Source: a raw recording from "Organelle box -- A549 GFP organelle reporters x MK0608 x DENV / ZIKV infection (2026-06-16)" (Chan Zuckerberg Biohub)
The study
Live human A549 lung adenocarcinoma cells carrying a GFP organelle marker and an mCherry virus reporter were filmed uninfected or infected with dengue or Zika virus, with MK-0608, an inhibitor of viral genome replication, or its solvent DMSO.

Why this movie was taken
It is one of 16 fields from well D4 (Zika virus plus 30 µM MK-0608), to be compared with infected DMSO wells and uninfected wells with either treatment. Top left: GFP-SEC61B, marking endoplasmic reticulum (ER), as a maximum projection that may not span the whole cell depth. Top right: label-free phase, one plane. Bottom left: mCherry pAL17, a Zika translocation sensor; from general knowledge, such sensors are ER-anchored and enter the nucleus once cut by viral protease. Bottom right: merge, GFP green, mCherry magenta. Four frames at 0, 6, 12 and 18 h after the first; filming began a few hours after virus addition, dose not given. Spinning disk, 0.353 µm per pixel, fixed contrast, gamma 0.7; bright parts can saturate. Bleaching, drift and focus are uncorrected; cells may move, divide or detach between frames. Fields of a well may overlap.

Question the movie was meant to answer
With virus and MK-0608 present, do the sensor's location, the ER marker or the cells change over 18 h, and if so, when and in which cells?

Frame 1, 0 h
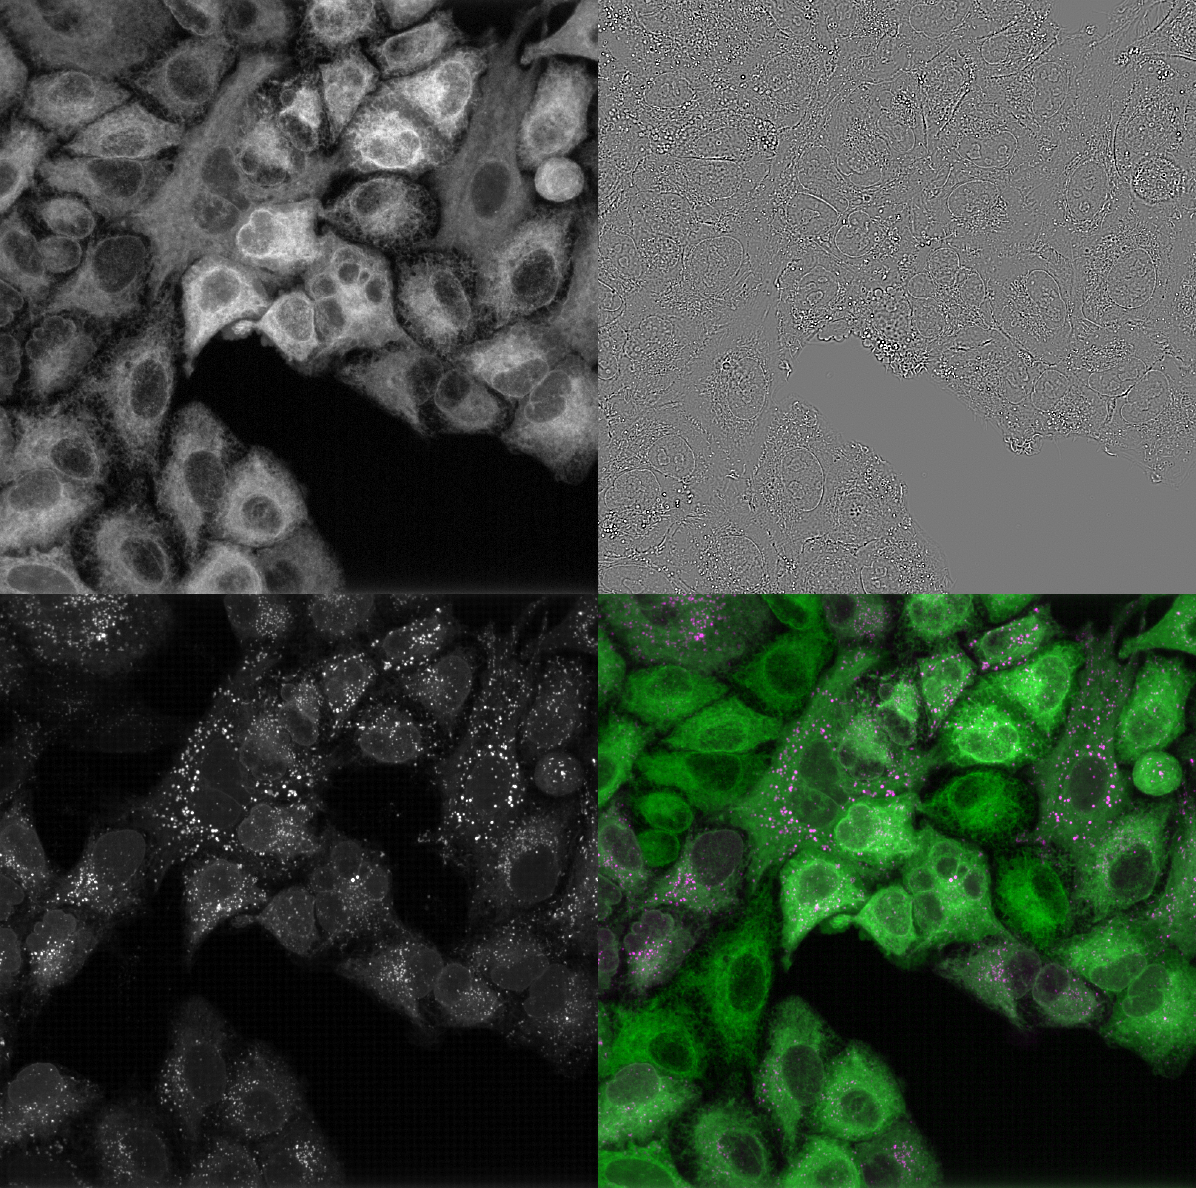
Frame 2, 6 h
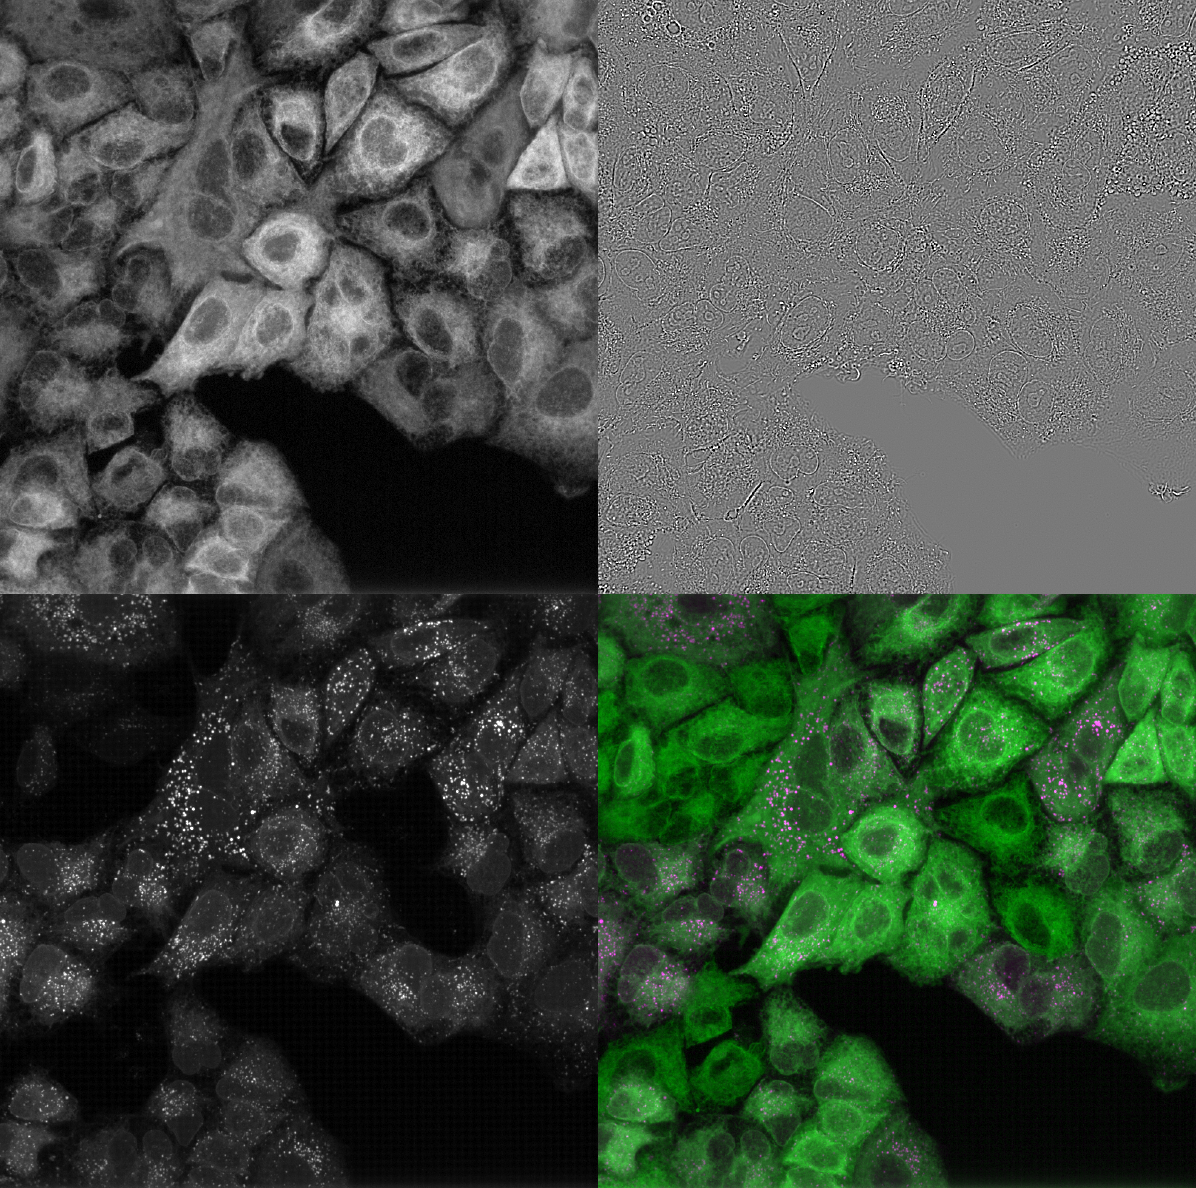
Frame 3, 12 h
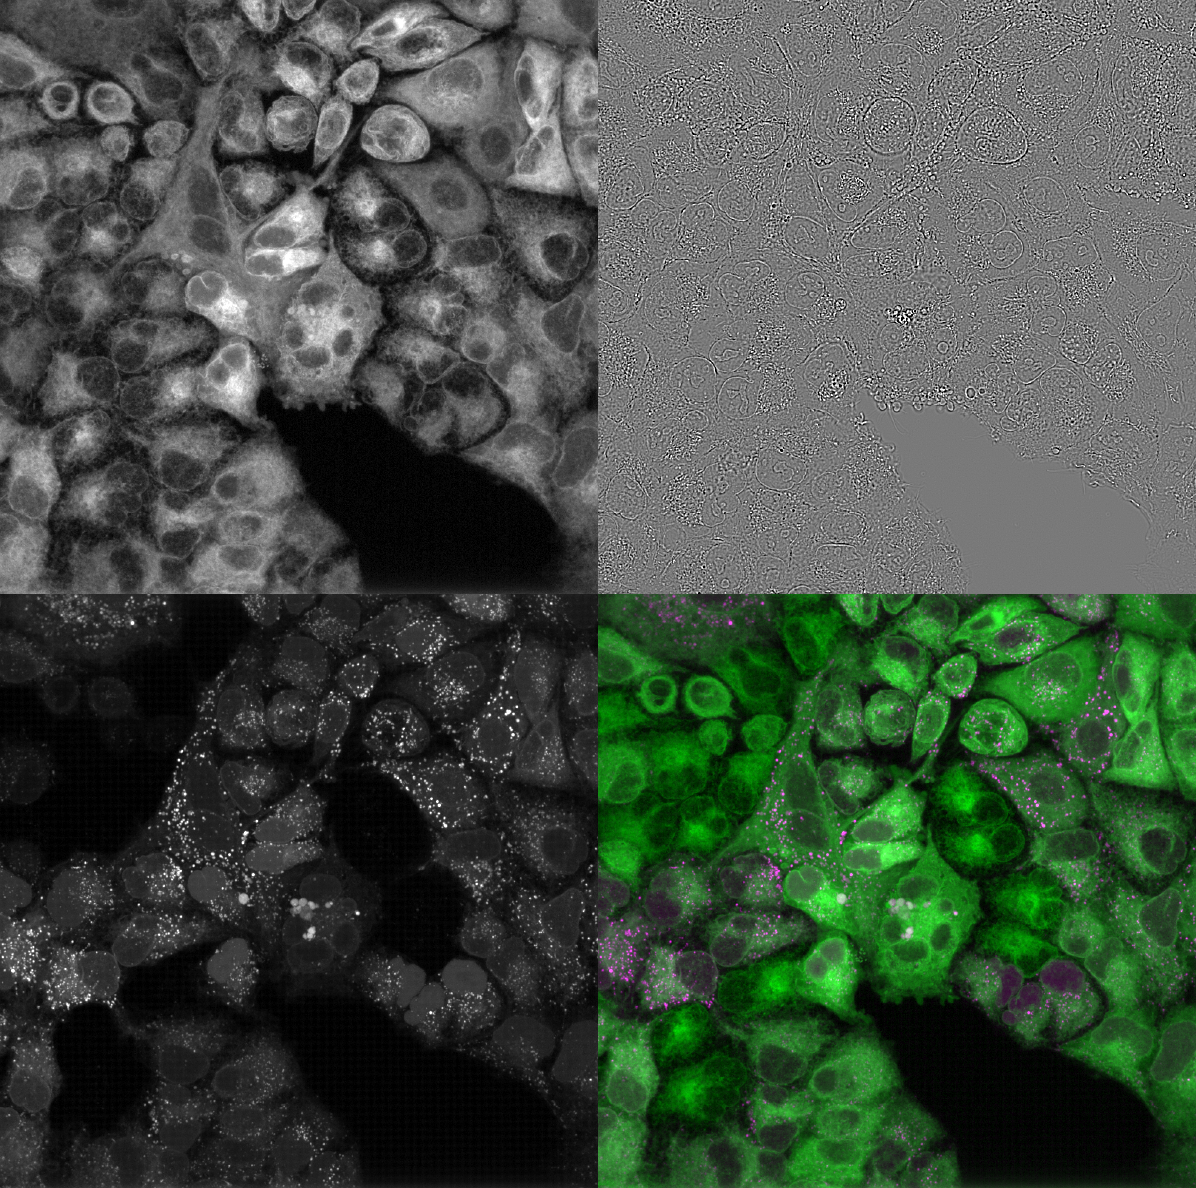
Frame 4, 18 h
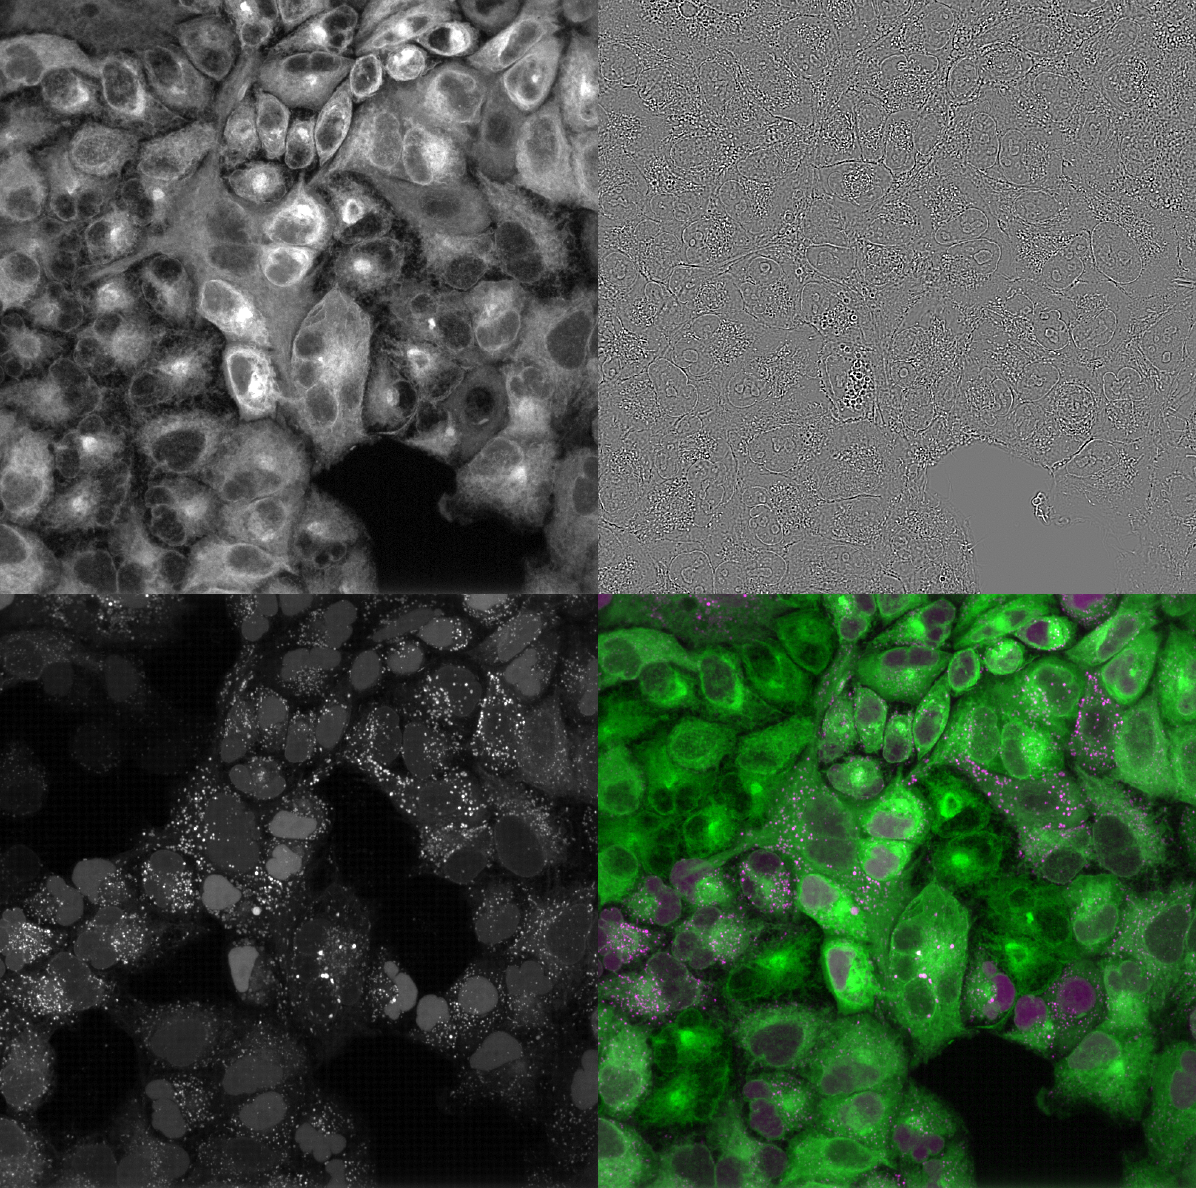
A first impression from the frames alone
ER gathers into juxtanuclear knots before, or in more cells than, clear nuclear sensor release. The frames show SEC61B condensing beside indented nuclei at 12 h in more cells than have clearly filled nuclei, and spreading at 18 h. The notes count about 10 then 35 knots, against about 5 then 30 filled nuclei. The untreated infected field has the same order at 6 h, and uninfected fields nearly lack knots. From other work, flaviviruses gather ER into replication compartments. I infer that early ER remodelling needs less viral protein than visible sensor accumulation does, or that released mCherry takes hours to build up. Knots also report in cells that carry no usable sensor. If membrane remodelling continues while genome copying is partly blocked, the drug may separate these two steps.

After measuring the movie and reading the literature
Zika gathers the ER before nuclei clearly fill
In Zika-infected lung cells the endoplasmic reticulum bunches up beside the nucleus before the infection sensor clearly fills the nucleus, but weak sensor release may already have begun, and an antiviral drug seems to delay both rather than separate them.

The weakest point first: whether sensor release has already begun when a knot appears is not settled. A GFP-normalised test, run to check this, put only 2 of 26 knot cells above the uninfected range. Tracking at short intervals, staining of viral proteins and drug doses are needed and cannot be done here.

Zika virus rebuilds the endoplasmic reticulum (ER), and its protease is thought to free the red sensor so that it collects in nuclei. The first reader saw ER knots in more cells, or earlier, than filled nuclei.

The knots are real and go with infection. Compact SEC61B peaks rise in 4 of 4 infected movies, from 4 to 46 in the main field, sooner without drug (7 to 82 and 1 to 50), and in 0 of 2 uninfected movies, which stay at 1-8. The green images are maximum projections, which can exaggerate thick ER near nuclei, but uninfected cells were processed alike and saturation is slight.

In sensor-positive cells of three fields, 22 of 26 knot cells had no clearly filled nucleus (ratio at or below 1.5), so knots do come before clear filling. A few cells had filled nuclei without a flagged knot. In the main movie part of the excess is trivial: 8 of 21 peaks at 12 h and 13 of 46 at 18 h lie in almost sensor-free areas.

Weak release may already be under way. The plain nuclear-to-ER ratio exceeds the uninfected 95th percentile in 20 of 26 knot cells and 23 of 55 others, or 17 and 19 when the knot is counted as ER. Against this, the second version is significant in only one of four fields, nuclear red signal is not clearly higher in the two untreated fields, and the GFP-normalised test, whose baseline is wide, finds nothing. Selection was by hand and not blind.

The drug does not plainly split the events. Drug fields at 12 h resemble untreated ones at 6 h in both readouts. At 18 h, though, drug fields have nearly as many peaks as untreated ones at 12 h but less nuclear sensor, so a modest split stays possible.

I favour, at about 60%, a shared cause: viral proteins rise, ER compacts, and nuclear red protein takes hours to become obvious. Cause and knot identity are inferred.

Nearest opened work: Zika gathers ER into perinuclear compartments as viral RNA rises (PMC10754076), and a dengue reporter in nuclei correlates with perinuclear ER (PMC9640912). What remains new is only the relative timing with and without MK-0608.

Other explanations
1. True order: ER remodelling begins at viral protein levels too low for detectable cleavage. For: 6/26 knot cells are within the uninfected range (9/26 with knot included), and the GFP-normalised test shows no clear release. Against: higher plain ratios in 4/4 fields; some filled nuclei lack knots. About 0.25; not resolvable at 6 h spacing.
2. Drug separates membrane remodelling from genome copying. For: lower nuclear ratio at drug 18 h than DMSO 12 h with near-similar peak counts. Against: drug 12 h matches DMSO 6 h; viral RNA was not measured. About 0.1.
3. Crowding, rounding or division. Against: crowded uninfected fields stay at 1-8 peaks. About 0.02 for the main effect; explains some false hits.
4. Projection, focus, bleaching or saturation. Maximum projection can brighten thick perinuclear ER and add ER signal over nuclei, so it could affect ratios. Uninfected cells processed the same way lack the rise, and saturation is slight. About 0.02 for knots.
5. Knots are SEC61B overexpression whorls or general ER stress provoked by infection. Not excluded; concerns identity, not timing.

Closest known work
Nearest: PMC10754076 (passages opened): ZIKV gathers ER into perinuclear main replication compartments, in >80% of infected cells at 32 hpi, formation synchronous with viral RNA from 16 hpi. Same: perinuclear ER gathering in live cells. Differs: HeLa, other ER marker, no protease sensor seen, no MK-0608.
PMC9640912 (opened): ER-anchored protease reporter plus ER marker, DENV in U2OS, 20-min frames; translocation from ~8 hpi, 50% at ~14 hpi, linear rise; perinuclear ER intensity correlates with nuclear reporter. Same pair of readouts. Differs: DENV, no knot-onset order, no polymerase inhibitor in the passages read.
PMC5850402 (passages opened): ZIKV NS4B-NS5 reporter in live A549; no ER marker seen.
PMC6714791 (passages opened): TBEV NS proteins remodel ER without RNA replication.
PMC4862633 (passages opened): 7DMA, the compound searched as MK-0608, inhibits ZIKV; RNA onset 10-12 hpi; no ER imaging seen.
PMC7708840 (abstract only): ZIKV dense central ER matrices.
Left as new: only the relative timing of knots and sensor in A549 with and without MK-0608.

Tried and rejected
Auto-segmentation missed indented nuclei beside knots, so it served only for baselines and field medians; comparing hand-placed infected nuclei with auto-segmented uninfected ones is itself a mismatch. I dropped my claim that knots usually do not precede the start of release: it weakened when the knot was kept in the ER ring and failed after GFP normalisation. Cells with too little ER ring or sensor were dropped. Tracking across 6 h gaps was not attempted. Detector counts are peaks, not cells.

